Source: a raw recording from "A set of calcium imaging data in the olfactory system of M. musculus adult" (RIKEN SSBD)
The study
In vivo two-photon GCaMP imaging of sensory neuron cell bodies, their axon terminals in glomeruli, and mitral/tufted cells, comparing activity during nasal airflow and during odors at several dilutions.

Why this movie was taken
It is one of many odor trials, not chosen for what it shows, and may be uneventful. A living, tracheotomized mouse; olfactory bulb mitral/tufted cells with GCaMP3 (brighter when calcium rises), probably dendrites in glomeruli (inferred). Odor: ethyl hexanoate 1:100 (inferred from the label) for 12 s, onset about 55 s, so offset about 67 s; times are inferred from signals in sampled trials, not recorded. Artificial sniffing, one cycle per 0.6 s (inferred). Both panels show the same 322 x 24 µm strip. Top: fluorescence, lightly smoothed. Bottom: dF/F against the 48-53 s mean, 4 µm blur: black no change, red +30%, yellow +80%, white +150% or more, blue -25%, cyan -50%. Detector offset not subtracted. 285 frames, 0.098 s apart, each a mean of 3 scans, covering 48.0-75.9 s of an 81 s recording. No motion or bleaching correction. No structures are labelled.

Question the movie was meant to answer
Does fluorescence in this strip change around the odor period or with the sniff cycle, and if so where, when and in which direction?

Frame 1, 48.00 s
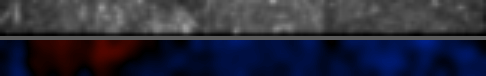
Mitral and tufted cells are the output neurons of the olfactory bulb. Each usually sends one apical dendrite into a single glomerulus, where it receives glutamate from sensory axons that all express the same odorant receptor. Periglomerular and short-axon cells shape that input, and granule cells inhibit the output cells through their lateral dendrites. GCaMP3 reports the calcium that enters as these cells depolarize and fire, with a lag of a few hundred milliseconds. Sensory neurons can also respond to airflow itself, so artificial sniffing may drive the bulb rhythmically even in clean air. The trial asks whether ethyl hexanoate, expected near 55 s, adds excitation, imposes inhibition or changes that rhythm.

The tissue is now in its pre-odor state. The mottled fluorescence, without clear round somata, fits dendritic neuropil, and a dim seam about 215 µm along the strip may be a border between glomeruli. Calcium is slightly above its baseline mean in a patch roughly 20–90 µm from the end nearer the brightest neuropil, and slightly below it across most of the rest. This unevenness probably reflects sniff-linked or spontaneous activity, though noise or slight tissue motion could also produce it; one frame cannot separate these.

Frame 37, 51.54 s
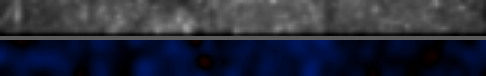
The mitral and tufted dendrites are still in their pre-odor state, but their calcium already rises and falls every 0.60 s, the inferred sniff period. The ripple runs nearly in phase along the strip. It is strongest, about ±6%, in the neuropil at 95–132 µm and beyond the dim seam, about ±4% in the middle territory (137–214 µm), and only about ±2% in the first (20–95 µm). In other mice, air movement without odor drives sensory neurons, partly by mechanosensation, and bulb output cells lock to it (PMC7378796), so airflow is the likeliest drive. Sideways tissue movement at this rhythm is too small to cause it; a slight focal movement could contribute.

Territories also differ from sniff to sniff. Middle-territory peaks build to about +10% near 50.1 s while the neighbour at 95–132 µm still dips to −10% between them, and the neuropil beyond the seam peaks alone at +14% at 50.75 s. These differences stop at the seam, which supports a glomerular border. Dendrites within a glomerulus share sensory input and are electrically coupled, so they can fluctuate together.

By 51.54 s most of the strip is about 5% below its mean. This moment is a trough of the ripple, so it needs no special inhibition.

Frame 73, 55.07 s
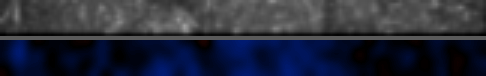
Mitral/tufted dendrites in two neighbouring territories each show one unusually large sniff-timed rise before the odor is expected. The neuropil beyond the seam peaks at about +15% at 53.11 s, and the middle territory at about +14% at 53.70 s, one sniff later. Each falls at its own ripple peak and fades before the next, so these look like single enlarged volleys in separate glomeruli. The first territory behaves differently: it lifts only to about +5% from 52.7 to 53.0 s, between expected peaks.

The outlines match those seen earlier and the seam again marks a boundary, which strengthens the glomerulus reading and makes whole-field motion less likely. Sensory input that varies from sniff to sniff could cause the large peaks. External tufted cells fire spontaneous rhythmic bursts in slices and could amplify it. The order does not run steadily along the strip, so it does not look like a travelling wave.

The 0.60 s ripple continues between these events, most regularly at 95–132 µm, and most territories other than the first share a peak near +8% at 54.29 s. At 55.07 s the strip is 2–7% below baseline, near a trough. No odor response is visible, but onset is only estimated and GCaMP3 lags.

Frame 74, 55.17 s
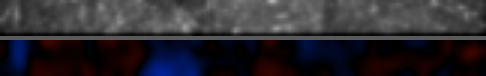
The mitral/tufted dendrites show no clear odor response yet: over a single 0.1 s step, calcium edges up in several territories, but only to about baseline. The middle territory climbs from about −7% to 0%, the first from −2% to +2%, and the neuropil beyond the seam from −2% to +1%, all well under +30%. The neuropil at about 95–132 µm stays near −6 to −7%.

This is no larger than the upstroke that begins many pre-odor sniffs, and it comes at the expected moment, just after a trough of the 0.60 s rhythm. It can therefore be explained by airflow-driven input alone. The neuropil that does not join normally follows the rhythm well, so its lag here may be noise or a slightly later input.

The near-simultaneous rise fits shared drive, such as an ordinary sniff or the earliest odor input, better than separate bursts. One step this small cannot decide; an odor response should grow and persist over following sniffs.

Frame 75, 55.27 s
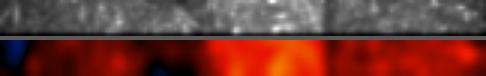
The middle territory of mitral/tufted dendrites is now strongly excited. Within 0.1 s, calcium across about 137–214 µm climbs from near baseline to roughly +35–50%, highest near 180–193 µm, where it had already edged up at 55.17 s. Its bright profiles intensify in place, which argues against tissue motion. The rise drops off steeply at the seam, and the neuropil at about 95–132 µm stays near baseline, as expected if one glomerulus is recruited as a unit.

The neuropil beyond the seam and the first territory also rise, but only to about +10–25%, supporting the shared drive suggested earlier. Probably the first odor-laden sniff is reaching several glomeruli, with receptors feeding the middle one more sensitive to ethyl hexanoate; coupling between its dendrites could synchronize the rise.

This rise exceeds the sampled pre-odor bursts, but a larger burst remains possible. Because odor onset was itself inferred from such signals, timing is weak evidence; persistence over later sniffs would be stronger.

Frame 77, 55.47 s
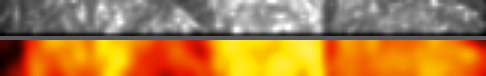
The mitral/tufted dendrites are now excited in every major territory, within about 0.2 s and so within a fraction of one inferred sniff. Calcium in the middle territory reaches about +60–80% at 55.37 s and about +75–90% at 55.47 s. The first territory starts later but climbs steeply, from roughly +10% to +50–80%, peaking at about 64–84 µm, and the neuropil beyond the seam reaches about +50–60%. This well exceeds the sampled pre-odor bursts and spans territories that had burst separately, so a shared sensory volley, probably the first odor-laden sniff, is now the better explanation.

The neuropil at about 95–132 µm also rises, to roughly +30–45%, so its earlier silence was delay or weaker drive, not exclusion. Less sensitive receptor input could explain this, as could lateral excitation or out-of-focus signal from its neighbours. The first 15 µm stays near baseline, arguing against uniform brightening. All responding territories are still climbing, partly reflecting GCaMP3's lag; persistence remains untested.

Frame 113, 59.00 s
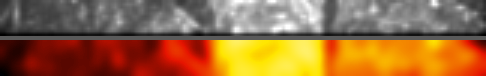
The mitral/tufted dendrites now answer each sniff with a volley, and the territories separate into sniff-following and transient responders. Middle-territory calcium dips to about +52% after its first volley, then a second volley lifts it to about +115% at 56.06 s, its maximum. Every 0.60 s it peaks again, at +101%, 92%, 88%, 88% and 84%, and falls to about +50–60% between most peaks. Beyond the seam, peaks hold near +93–95% at 56.16 and 56.75 s, then decline to about +69% by 58.51 s, with troughs falling to +40%. Repeated odor-laden inhalations are therefore the probable drive, rather than one spontaneous burst.

The first territory reaches about +70% at 55.57 s and falls smoothly to +11% by 56.35 s, with no second volley. It then rises again to about +28% around 57.9 s, spanning more than one sniff, and fades by 58.8 s. The drop is compatible with GCaMP3 decaying after little renewed input. Adapting sensory input could do this, as could inhibition; in other mice, changes in output across sniffs mostly followed the glutamate input (PMC8059884).

The neuropil at about 95–132 µm also follows each sniff, between about +10% and +30%, so it behaves separately from the first territory.

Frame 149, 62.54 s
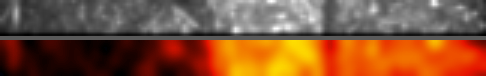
The strongly driven mitral/tufted dendrites keep receiving a volley with each sniff, but the volleys ride on a falling level. Middle-territory peaks decline from about +84% at 59.0 s to +77%, 71%, 67% and 63% by 61.46 s, then hold at +66–68%; troughs fall from about +50% to +30–34%. Beyond the seam, peaks fall from about +69% to +50–55%. The repeated upstrokes show continuing input. Sensory adaptation or presynaptic inhibition of axon terminals could weaken it; bleaching may add a little, but brightness was not falling steadily before odor.

The first territory re-enters activity for a time: it rises to about +20% at 59.7 s and +28% at 60.28 s, together with volleys in its neighbours, then returns near baseline by 61.1 s and stays there. This exceeds any of its pre-odor fluctuations. It probably receives intermittent odor input, or its cells pass threshold on only some sniffs; clear inhibition is not seen.

The neuropil at 95–132 µm still follows each sniff, though its troughs sink from about +8% to near baseline. A thin profile near 10 µm brightens with the volleys, reaching about +30% at 60.28 s and remaining raised. It stays in place, so it is more probably an active process than a shifting structure.

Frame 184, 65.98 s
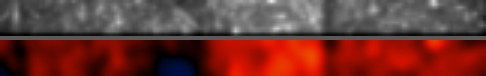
The mitral/tufted dendrites keep responding to every sniff, and the middle territory barely weakens over these 3.4 s. Its calcium swings between peaks of about +55–68% and troughs of +28–34%; the last peak, +61% at 65.59 s, is close to those near 64 s. The low value at 65.98 s is a trough of this rhythm, so it does not show that odor drive is failing. Sensory input and output here have probably reached a near-steady state, in which each sniff renews what GCaMP3 loses between sniffs.

Beyond the seam the same rhythm rides on a slow decline, with peaks falling from about +54% to +41% and troughs from +30% to +21%. That territory therefore adapts further, perhaps through its sensory axons; in other mice, adaptation differs among glomeruli and already appears in the glutamate input (PMC8059884).

The neuropil at about 95–132 µm follows the sniffs from about +15–25% down to baseline. Its lower part dips to about −4% at two troughs, which needs no added inhibition, because it also fell below baseline at pre-odor troughs.

The first territory stays under +12% until 65.4 s, then begins a new rise, reaching about +27% at 65.69 s and falling to +14% by 65.98 s.

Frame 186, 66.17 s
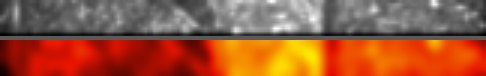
The mitral/tufted dendrites are re-excited together by another sniff-borne sensory volley, probably while ethyl hexanoate is still present. Within 0.2 s, calcium in the middle territory doubles, from about +28% to +60%, and beyond the seam it climbs from about +21% to +43%. The first territory rises from about +14% to +25%, roughly evenly over the two 0.1 s steps, so it joins this volley but less strongly. Bright profiles intensify in place, which argues against movement.

The upstroke begins about 18 sniff cycles after the onset rise, at nearly the same phase, and continues the unbroken 0.60 s rhythm. In the middle territory that rhythm averages about ±17% during odor, some four times its pre-odor size. Odor therefore strengthens what each sniff delivers, rather than creating the rhythm. Receptors in the sensory axons would be driven by odor on top of airflow.

The neuropil at about 102–130 µm rises from about baseline to +20%. This is larger than most of its pre-odor swings, so most of this rise is probably the ordinary sniff rhythm with some added odor drive.

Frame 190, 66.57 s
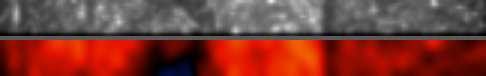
The mitral/tufted dendrites complete another sniff-paced excitation cycle. Calcium in the middle territory peaks near +63% at 66.28 s, then falls to about +33%; beyond the seam it falls from about +46% to +17%. Both return close to their levels at 65.98 s, one sniff earlier. Sensory input probably pauses between sniffs, letting the indicator signal decay, with feedback inhibition perhaps speeding the fall.

The first territory follows another course: it sags to about +17% at 66.37 s, then climbs to about +27% by 66.57 s while its neighbours fall. This opposite change argues against uniform dimming. It could reflect a later-phase input, release from inhibition or a burst that builds independently of the shared rhythm; one cycle cannot decide.

The neuropil at about 102–130 µm falls to near baseline, and its lower edge to about −3%. It dropped further than this at many pre-odor troughs, so the dip is probably the low point of its usual sniff rhythm on a small odor-driven lift. It does not by itself show odor-evoked inhibition, and a cyclic focal shift is not excluded.

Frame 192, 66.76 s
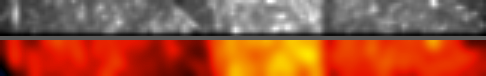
The mitral/tufted dendrites receive another volley, on time with the 0.60 s sniff rhythm that has run through the odor period. Calcium in the middle territory climbs from about +33% to +58%, slowly at first and then steeply, and beyond the seam from about +17% to +38%. The middle level matches that at 66.18 s, one cycle earlier, and the level beyond the seam is slightly lower, so drive has changed little between these sniffs. Ethyl hexanoate is probably still arriving. Airflow contributes too, but before odor it produced only about ±4–6% in these territories.

The first territory takes little part in this upstroke: it edges from about +27% to +30%. Its activity is therefore less tightly tied to the shared rhythm, perhaps because it receives a later-phase input or because a longer burst is still building.

The neuropil at about 102–130 µm again rises from near baseline to roughly +18% alongside its neighbours. Such rebounds also occurred before odor, so they are a regular sniff-locked event. Weak airflow-driven excitation is the simplest cause, while an airflow-linked focal shift would recur the same way.

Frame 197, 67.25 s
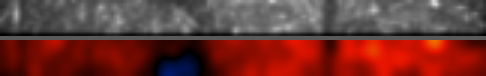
The mitral/tufted dendrites finish another volley, but the middle territory then keeps losing calcium, perhaps the first sign that odor drive is failing. It peaks near +62% at 66.87 s, falls mainly after 66.96 s, and reaches about +20% by 67.25 s, below its previous troughs of about +28–33%. One sniff earlier it had begun to rise again near this phase. Ethyl hexanoate may be clearing near the expected offset, though a slightly late or weak volley would look similar.

Beyond the seam, calcium peaks near +46%, drops to about +23% at 67.16 s, then edges up to +26%. That neuropil may be receiving another input, perhaps airflow, but one small step is weak evidence.

The first territory climbs to about +36% at 66.96 s, stays at +31% at 67.06 s, then falls to about +14%; unlike last cycle, it declines with its neighbours.

The neuropil at about 105–131 µm drops to near baseline, and to about −7% at its lower edge. Its ordinary sniff troughs before odor went at least as low, so this need not be inhibition.

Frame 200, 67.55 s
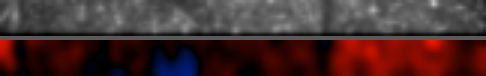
The middle territory's mitral/tufted dendrites miss an expected volley, strengthening the case that odor drive has ended there. The rhythm, regular since odor onset, predicts another peak near 67.45 s, yet calcium falls smoothly from about +20% to +5%. This looks like GCaMP3 decaying without renewed input. Ethyl hexanoate has probably cleared below what this glomerulus detects, and airflow alone does not reproduce its large volleys, just as it did not before odor.

Beyond the seam, calcium holds near +22–26% through 67.45 s before slipping to about +16%. Coming when decay was expected, that pause suggests a weak input from residual odor or airflow. The first territory fades to near baseline.

The neuropil at about 102–131 µm holds near baseline through 67.46 s, then slips to about −4%, lower at its edge. It pauses instead of making its usual rebound. Because it rebounded at each sniff before odor, those rebounds do not require odor. Decay of its odor-driven lift may be masking a small airflow-driven rise here; inhibition or a slight focal shift is possible but not needed.

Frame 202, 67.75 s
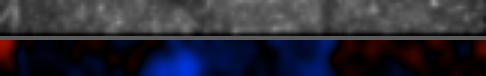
The mitral/tufted dendrites have lost their odor-driven excitation, and the middle territory now slips just below its pre-odor mean. At 67.75 s, at a trough of the sniff rhythm, that territory reads about −5%, against about +20–33% at the troughs late in the odor. Beyond the seam, calcium drops from about +16% to near baseline, so the weak input suspected there did not last. The first territory settles around baseline.

The neuropil at about 95–132 µm falls to about −11%, and to about −18% in its lower part. Its average is close to its ordinary pre-odor troughs, so the fall may simply be the low phase of its sniff rhythm now that the odor-driven lift is gone. The same applies to the middle territory, which reached −7 or −8% at some pre-odor troughs. An inhibitory aftereffect from granule or periglomerular cells is possible, as is a small focal shift, but neither is required by these values. Whether airflow alone sustains a rhythm should show over the next sniffs.

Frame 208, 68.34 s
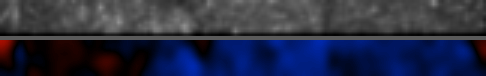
The sniff rhythm continues in some mitral/tufted dendrites after the odor response has ended, while the middle territory stays quiet. At 68.05 s, two sniffs after the last large peak, the neuropil at about 95–132 µm climbs from about −11% to baseline, the first territory reaches about +8%, and the neuropil beyond the seam about +4%. By 68.34 s all have fallen back. The size and timing at 95–132 µm match its pre-odor ripple, so airflow-driven input is the likeliest cause; residual odor or a focal movement could add to it. The first territory fades slightly later than the neuropil beyond the seam.

The middle territory scarcely joins: it stays at about −4 to −6% through the expected peak, then sinks to −10%. Failure to rise with its neighbours separates it from an ordinary trough. Reduced sensory drive after a long stimulation or post-odor inhibition could explain this.

Beyond the seam, calcium reaches about −8% at 68.34 s, but averages near baseline over the whole sniff, so it has not clearly entered a low state. The first territory, near baseline, argues against uniform dimming.

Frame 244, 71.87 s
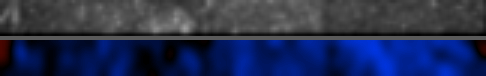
The mitral/tufted dendrites of the middle territory and beyond the seam settle into a low-calcium state for 3.5 s, but airflow still drives them weakly. Averaged over each sniff, the middle territory stays near −8 to −10%, while beyond the seam the level sinks from about −7% to −12%. Both keep a 0.60 s ripple of about ±3%, roughly half their pre-odor size. The neuropil at 95–132 µm, averaging within a few percent of baseline, keeps a ripple of about ±5%, nearly its pre-odor size. The strongest odor responders are thus the ones whose resting calcium and sniff rhythm both shrink. Sensory adaptation or prolonged inhibition could do this. Bleaching is a weaker explanation because brightness there did not fall steadily before odor, and sideways drift of about 1 µm is too small to matter away from the strip's ends.

The first territory drifts slightly below baseline, rises to about +8% across 20–100 µm at 70.4–70.8 s, then fades by 71.0 s. The event resembles its small pre-odor rises and is not shared by the middle territory, so some excitability there survives the odor.

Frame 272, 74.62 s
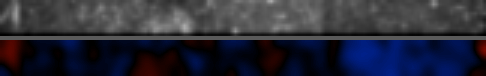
The mitral/tufted dendrites of the middle territory and beyond the seam remain in their low state, then show a stronger sniff-timed rise at the end. Beyond the seam, calcium ripples between about −9 and −19%, with sniff means falling to about −16%; the middle territory ripples between about −4 and −12%. At the sniff peak of 74.62 s they reach about −9% and −1%, the highest peaks since 72 s. A larger airflow-driven volley, waning inhibition or recovering sensory input could explain this. One peak cannot show that the low level itself is reversing.

The 0.60 s rhythm is otherwise unbroken, and is again clearest in the neuropil at about 95–132 µm, which swings between about −11% and +4%.

The first territory goes its own way. It rises from about −5% to at most +3% near 74.0 s, drifting over more than one sniff, and is back just below baseline by 74.62 s. This is close to its flicker level and may be spontaneous, but its fading while others rise argues against uniform brightening.

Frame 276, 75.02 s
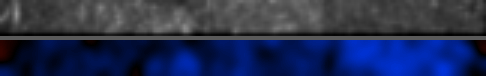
The mitral/tufted dendrites fall to the next trough of their sniff rhythm. After peaking at 74.62–74.72 s, calcium drops by 75.02 s from about −9% to −16% beyond the seam, and from near baseline to −9% in the middle territory. The neuropil at about 95–132 µm follows, from near baseline to about −9%. The fall takes about 0.3 s, half a sniff, which is plausible for GCaMP3 once input pauses.

The peak lands where the odor rhythm, carried forward 13 sniffs, predicts one, and the weaker ripple before it kept the same timing. Airflow-driven input is therefore the likeliest cause, with a sniff-linked focal movement not excluded. The first territory stays just below baseline and barely takes part.

The trough beyond the seam is a little shallower than the −19% at 74.33 s, so any lifting of the low state is slight so far. A brief input riding on lasting inhibition, reduced sensory drive or slow focal drift fits equally well.

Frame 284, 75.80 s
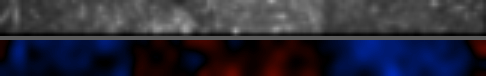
The mitral/tufted dendrites continue to be excited weakly at sniff intervals, which fits continuing airflow-driven input. Beyond the seam, calcium rises to about −10% at 75.22–75.32 s, sinks to −17% at 75.51 s, then recovers to −9% by 75.80 s. The middle territory climbs from about −8% to +3% within 0.3 s, its first reading clearly above baseline since the odor response ended. Both rises fall on the predicted sniff peaks, one and two cycles after 74.7 s, though the last is cut off by the end of the interval.

The peaks of the middle territory have risen over recent sniffs, so its sniff-driven excitation seems to be recovering. That shows it is still excitable and that any bleaching there is modest.

At 75.31 s dendrites at about 80–115 µm also rise, to only about +5–7%, and fade within 0.2 s. This small event overlaps the edge of the first territory but does not overturn a border near 90–95 µm, where the sniff rhythm and slow activity have differed on the two sides throughout.

Beyond the seam, calcium stays low; lasting inhibition, reduced input and focal drift remain unresolved.

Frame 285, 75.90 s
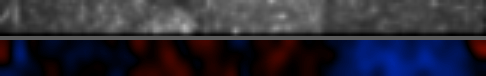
The mitral/tufted dendrites barely change over this last 0.1 s step, at an expected sniff peak. The middle territory levels off patchily at about +2%, which fits weak airflow-driven input; the movie ends before any fall could confirm it. The first territory eases from about −4% to −1%, little more than flicker. Beyond the seam, calcium holds near −10%. Even at a sniff peak it does not regain baseline, so its low state outlasts the inferred odor offset by almost 9 s. Lasting inhibition, reduced sensory input or focal drift could hold it there; bleaching alone fits less well with peaks that have begun to rise again.

Overall, a 0.60 s sniff rhythm runs through the whole recording: about ±4–6% before odor in the territories from 95 µm onward, growing about fourfold in the middle territory and twofold beyond the seam during odor, then shrinking to about ±3% in both. Odor also lifts the mean level, with steady sniff-following in these two territories and a strong first response with later intermittent bouts in the first. Whether inhibition causes the later low state remains unresolved.

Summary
Mitral and tufted cell dendrites receive sensory input in glomeruli, and GCaMP3 reports the calcium that enters when they are excited. The strip behaves as several territories, probably glomeruli, with borders near 90–95, 135 and 215 µm.

Before odor, calcium already ripples every 0.60 s, about ±6% at 95–132 µm and beyond the seam, ±4% in the middle territory (137–214 µm) and ±2% in the first (20–95 µm). Two single enlarged peaks, +14–15%, occur at 53.1 and 53.7 s. From about 55.2 s all territories are excited within a fraction of a sniff, probably by the first odor-laden inhalation. The middle territory peaks at about +115% at 56.06 s and the neuropil beyond the seam at about +95% at 56.75 s. Both then follow every sniff on a falling level; middle-territory peaks level off near +55–68% from 61.5 s. The first territory reaches +70%, falls to +11% by 56.35 s, then shows irregular bouts of about +28–36%.

The middle territory misses the volley expected near 67.45 s and is below baseline by 67.75 s. Afterward, sniff means settle near −8 to −10% there and −12 to −16% beyond the seam, with partial recovery in the last 1.5 s; at 75.90 s they read about +2% and −10%.

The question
Yes. Around the odor period, fluorescence rises in every major territory (55.2–55.5 s) and stays raised in the middle territory and beyond the seam until about 67 s, then falls below its pre-odor level in those two. Odor timing was inferred from such signals, so the match to odor is not independent evidence.

Fluorescence also changes with the sniff cycle throughout: upward at one fixed phase, before, during and after odor. In the middle territory the ripple is about ±4%, ±17% and ±3% in those periods; beyond the seam it is ±6%, ±12% and ±3%; at 95–132 µm it is ±6%, ±9% and ±5%. The first territory follows it weakly and irregularly. Three further trials of this field show the same pattern. No airflow-off control was available, so airflow is the probable drive, not a demonstrated one. Sideways motion is too small to produce the ripple, but small focal motion cannot be excluded, especially for the weak ripples.

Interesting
1. Odor enlarges a sniff rhythm that is already present, unequally: about fourfold in the middle territory but only about 1.4-fold at 95–132 µm. Air movement can drive sensory neurons without odor (PMC7378796), so receptors may differ in their relative sensitivity to airflow and ethyl hexanoate. I am confident of the difference, not the cause. Imaging axon terminals with airflow on and off, across dilutions, would test it.

2. The middle territory follows every sniff, while the first gives one strong response and then irregular bouts, whose times differ between trials. This could reflect adapting input, threshold or inhibition. In other mice, diverse output time courses mostly matched the glutamate input (PMC8059884), so input should be measured first; imaging glutamate and calcium together, then blocking GABA receptors locally, would separate these.

3. After odor, the two strongest sniff-following territories lose both resting calcium and about a third to half of their pre-odor sniff ripple, while 95–132 µm keeps most of its ripple. All four trials show this, and baseline brightness beyond the seam recovers by the next numbered trial, so bleaching cannot explain most of it. Sensory adaptation or lasting inhibition are both possible. Longer recordings, odor-free trials and terminal imaging would test them.

